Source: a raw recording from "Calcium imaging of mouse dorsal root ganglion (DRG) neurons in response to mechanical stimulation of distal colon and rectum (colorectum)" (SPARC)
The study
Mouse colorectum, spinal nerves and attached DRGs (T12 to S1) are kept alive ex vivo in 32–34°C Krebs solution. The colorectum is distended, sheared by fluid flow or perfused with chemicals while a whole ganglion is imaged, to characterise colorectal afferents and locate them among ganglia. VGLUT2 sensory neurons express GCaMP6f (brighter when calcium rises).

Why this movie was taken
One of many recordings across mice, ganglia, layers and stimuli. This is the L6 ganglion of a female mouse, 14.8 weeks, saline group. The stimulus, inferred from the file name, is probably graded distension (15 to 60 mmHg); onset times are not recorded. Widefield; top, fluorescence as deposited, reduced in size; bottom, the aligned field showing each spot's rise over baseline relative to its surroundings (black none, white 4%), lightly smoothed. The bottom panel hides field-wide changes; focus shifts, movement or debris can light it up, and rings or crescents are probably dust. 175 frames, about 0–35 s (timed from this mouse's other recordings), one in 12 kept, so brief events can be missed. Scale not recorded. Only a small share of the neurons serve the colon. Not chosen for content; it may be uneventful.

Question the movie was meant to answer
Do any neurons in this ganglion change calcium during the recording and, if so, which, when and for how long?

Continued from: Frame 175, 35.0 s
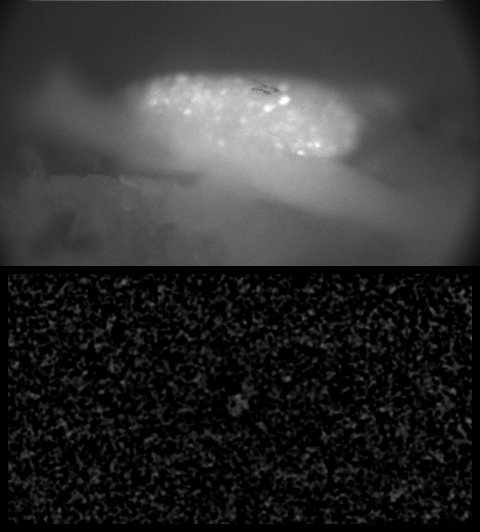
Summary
Sensory neurons in the L6 ganglion carry signals from peripheral tissues, including the colorectum; in this preparation most recorded colorectal afferents lie in L6 (PMC6513768). Spikes invading a soma open calcium channels, so GCaMP6f brightens, then dims as calcium is cleared. Most neurons showed no detectable response.

Something pulled the ganglion four times, at about 4.2–8.9, 10.6–15.5, 17.1–22.1 and 23.6–28.5 s. Each pull lasted about 5 s, came about 6.5 s after the last and was larger. This matches graded distension in 5 s steps from 15 to 60 mmHg (PMC6513768), so the movement probably marks the stimulus, although pressure was not recorded.

A few somata brightened with the pulls, each with its own time course. One compact soma among the small neurons at one end rose by about 2–3% in the first three and not in the fourth. The fourth displaced the tissue by more than half a soma's width and lit up edges and dust, so most of its signals were mechanical.

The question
Yes, probably. The compact soma was raised for about 5 s in each of pulls 1–3, from about 4.4, 10.7 and 17.1 s. It fell to half about 0.4–0.6 s after the tissue returned in pulls 2 and 3, later than dust signals, as calcium would. It is visible at 11.1 s and strong at 22.1 s, and absent at 0.0 and 35.0 s. A broad soma at the opposite end rose in all four, sagging during the later ones; its fourth response is least secure. A small soma near it rose in the first three, more irregularly, and briefly in the fourth. A soma on the upper margin rose mainly in the first two.

The neuron just inside the brightest pair was raised at 0–4.5, about 12.5–20.5 and after 33.4 s, including when the tissue was at rest, so it is active but not clearly stretch-driven. A neighbour near the upper margin was active only before the first pull, at 0–4 s.

The many spots at 26.6 s mostly share the displacement and do not count. A contribution from focus change to the step-locked cells cannot be fully excluded, and brief or weak firing may have been missed.

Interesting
1. The compact soma answers the three smaller pulls but not the largest. It may stop firing, or move out of focus. Spots at the same places as the compact, broad, small and upper-margin somata also brighten when this ganglion is recorded during mucosal shear, as muscular-mucosal afferents would (PMC6513768). Confidence is good that these are responsive cells, moderate that distension drives them here. The unskipped recording with a pressure trace and nerve block would test it.

2. The ganglion moves in four growing steps and returns each time. The distending colorectum probably tugs it through the nerves, and the other distension recording of this ganglion shows the same pattern. Displacement is certain, its source probable. Synchronised pressure and video records would confirm it, and would turn tissue movement into a stimulus clock for recordings without one.

3. The neuron inside the brightest pair fires at rest, falls silent through the first pull and bursts across the second and third. This could be spontaneous activity, or input from another organ. Confidence is moderate that it fires, low on the cause. Longer unstimulated recordings and blocking nerve conduction would separate the two.

